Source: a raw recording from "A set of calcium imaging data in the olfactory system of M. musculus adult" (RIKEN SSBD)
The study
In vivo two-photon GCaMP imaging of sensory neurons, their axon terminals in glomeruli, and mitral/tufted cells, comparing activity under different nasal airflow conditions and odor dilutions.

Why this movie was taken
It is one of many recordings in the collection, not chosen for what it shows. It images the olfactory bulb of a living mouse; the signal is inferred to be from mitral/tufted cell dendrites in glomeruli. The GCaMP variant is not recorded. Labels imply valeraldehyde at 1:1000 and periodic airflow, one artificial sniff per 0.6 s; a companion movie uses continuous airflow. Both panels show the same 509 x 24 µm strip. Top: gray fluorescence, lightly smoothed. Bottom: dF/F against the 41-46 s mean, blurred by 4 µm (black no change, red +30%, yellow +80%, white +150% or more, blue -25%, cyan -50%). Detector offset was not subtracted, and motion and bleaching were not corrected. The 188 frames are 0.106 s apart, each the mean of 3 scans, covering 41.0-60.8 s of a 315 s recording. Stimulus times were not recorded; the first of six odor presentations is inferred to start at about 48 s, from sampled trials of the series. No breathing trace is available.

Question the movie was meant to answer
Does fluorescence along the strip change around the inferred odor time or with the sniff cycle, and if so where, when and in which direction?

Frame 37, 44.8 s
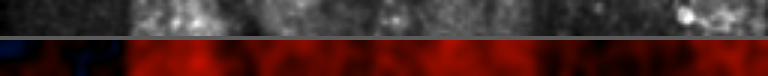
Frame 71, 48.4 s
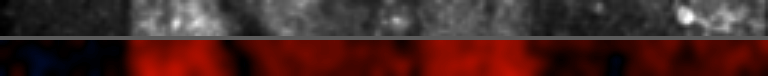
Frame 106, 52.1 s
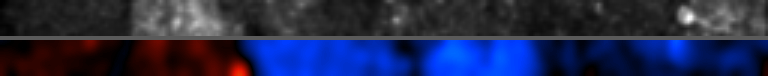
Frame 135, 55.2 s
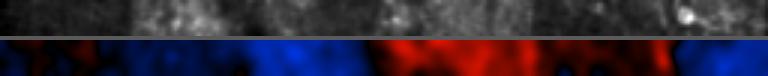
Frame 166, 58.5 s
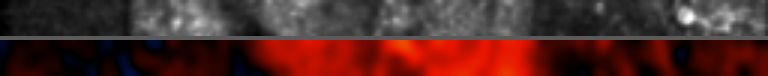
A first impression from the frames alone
Interglomerular tissue becomes active late and stays raised while the glomeruli are suppressed. The gap is near baseline at 49.5 s, clearly raised at 50.0 s, peaks near +65% at 50.5 s, and is still positive at 51.2-51.7 s, when the second and broader domains are at their lowest. It is patchy: one part of the gap and a spot at the second domain's edge light first, and another part dominates later, as if different cells take turns. Timing and position would suit juxtaglomerular cells that help impose the suppression, but the labelled cell type is only inferred, and external tufted somata or passing dendrites would look similar. Because the gap is dim and offset was not subtracted, its true relative change is probably larger.

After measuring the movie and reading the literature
A spot between glomeruli outlasts the odor response
In both recordings of one mouse brain strip, a small cell-like spot between two odor-processing units brightens a few tenths of a second after the strongly driven units and stays bright while they dip below rest; whether it causes any of that dip is untested, and a delayed, slowed copy of the units' own response describes it well.

What cannot be tested comes first: cell type, inhibition and trial-by-trial order are out of reach, with one strip, two movies and one odor presentation in each. The claim that interglomerular cells help impose suppression is therefore untested.

What is seen is real. A small round body low in the gap between the first and second domains brightens and remains bright while the second and third domains lie below rest, in 2 of 2 movies: +135% against a pre-odor maximum of 6% with periodic airflow, +45% against 10% with continuous airflow. It half-rises 0.6-0.7 s after those domains and half-decays 1.5-1.8 s after them. An upper gap patch and a spot on the second domain's edge rise earlier than the body but also after the domains. They outlast the domains clearly in the periodic movie; in the continuous one they mostly follow their neighbours (R2 0.88), and the spot itself later falls below baseline. So the reader's "gap" is several structures, of which the body is the reproducible one.

Neighbour movement is at most 0.10 px and no frames repeat. Averaging three scans into 0.106 s frames cannot make lags or tails this long.

Two suppressions were merged in the reader's account. The first domain dips weakly during odor. Under one common rule the upper patch and edge spot cross threshold before that dip and the body after it, in both movies, with gaps of only one to four frames that signal size alone could produce. I withdraw my earlier view that the gap starts too late. The second and third domains are excited first and undershoot from 50.4-50.7 s, after the gap is active; this order is expected for any odor-excited element.

A test made on review counts against a special role. A delayed, slowed copy of the third domain's excitation reproduces the body (R2 0.96 and 0.87, delay 0.42 s, time constant 1.6 and 1.3 s). Slow calcium alone could give the persistence. Removing the delay lowers the fit to 0.81 and 0.75, so some late recruitment may remain. A fibre far from the gap also stays slightly raised in both movies, so persistence is not confined to the gap.

A juxtaglomerular cell is the likeliest identity, including external tufted, which would fit the inferred label. The nearest paper opened, PMC4219419, reports fast tufted responses and diverse glomerular interneuron time courses; PMC6397951 reports slow JG cells without visible respiration coupling. What is left as new is one local example set against glomerular undershoot. The remaining five presentations per recording would show whether body onset predicts undershoot depth.

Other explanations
1) External or superficial tufted soma, or M/T dendrite, with slow calcium clearance (about 33%; overlaps the best explanation for external tufted). For: M/T label inferred; the slow-copy fits; a distant fibre is also still raised in the undershoot in both movies (+0.20 to +0.27 at 51.2-51.5 s). Against: that fibre rises with the odor, the gap later.
2) Out-of-focus glomerular light: under 5% for the body, which rises above its ring in both movies; open for upper patch and spot in C (R2 0.88).
3) Tissue shift (under 3%): neighbour moves 0.10 px at most. 4) Vessel or glia (under 5%): not directly tested.
5) The gap starts the first domain's dip. Not settled. With one 6-frame, 3 SD rule, gap patch/spot cross first: P 49.68/49.58 against dip 49.79; C 49.05/48.94 against 49.36 s. The body crosses later: P 49.89, C 49.58. Larger signals cross earlier, so 1-4 frame differences do not order cause and effect. My earlier statement that the dip precedes the gap is withdrawn.
6) Undershoot from reduced drive or granule cells, gap incidental: compatible with all data, not separable.

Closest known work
Nearest: PMC4219419 (opened, passages): tufted cells adapt fast and have fast decay; glomerular interneurons and mitral cells have diverse time courses. Same: slow signal beside fast tufted-type signal. Left as new: only one local example, overlaid on neighbouring glomerular undershoot. PMC6397951 (opened, passages): JG onset spread about 150 ms, slow-rising subset, no respiration coupling seen; lags here are longer (0.3-0.7 s half-rise). PMC3578271 (opened, passages): JG ON, OFF and inhibited cells within 20 um of a glomerulus; here the rise is not clearly at offset. PMC6597857 (opened, passages): PG/short-axon cells mostly short latency, some short-axon cells long-lasting; the lag here argues against rapid feedforward action. PMC13379368 (opened, passages): PG cell dynamics in awake mice; no overlay on glomerular undershoot in the passages read. PMC6367436, PMC6565375, PMC7304284: abstracts only.

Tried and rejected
Rejected: shift, duplicate frames, clipping in P. Averaging: each frame is 3 scans over 0.106 s, which cannot create 0.3 s lags or a 1-2 s tail; blurring (4 um, colour panel) can merge and dilute spots, so measures come from the lightly smoothed gray panel. The excerpt contains one of six presentations and cannot show reproducibility. Baseline choice and unsubtracted offset alter amplitude, not order. Single-frame threshold for the first-domain dip failed in P because of sniff rhythm; trailing one-cycle means worked, with C as the visible case. That test overturned my earlier claim that the gap starts too late for the first domain's dip. Registration inside the gap was unreliable and not used. Literature searches found no such overlay.

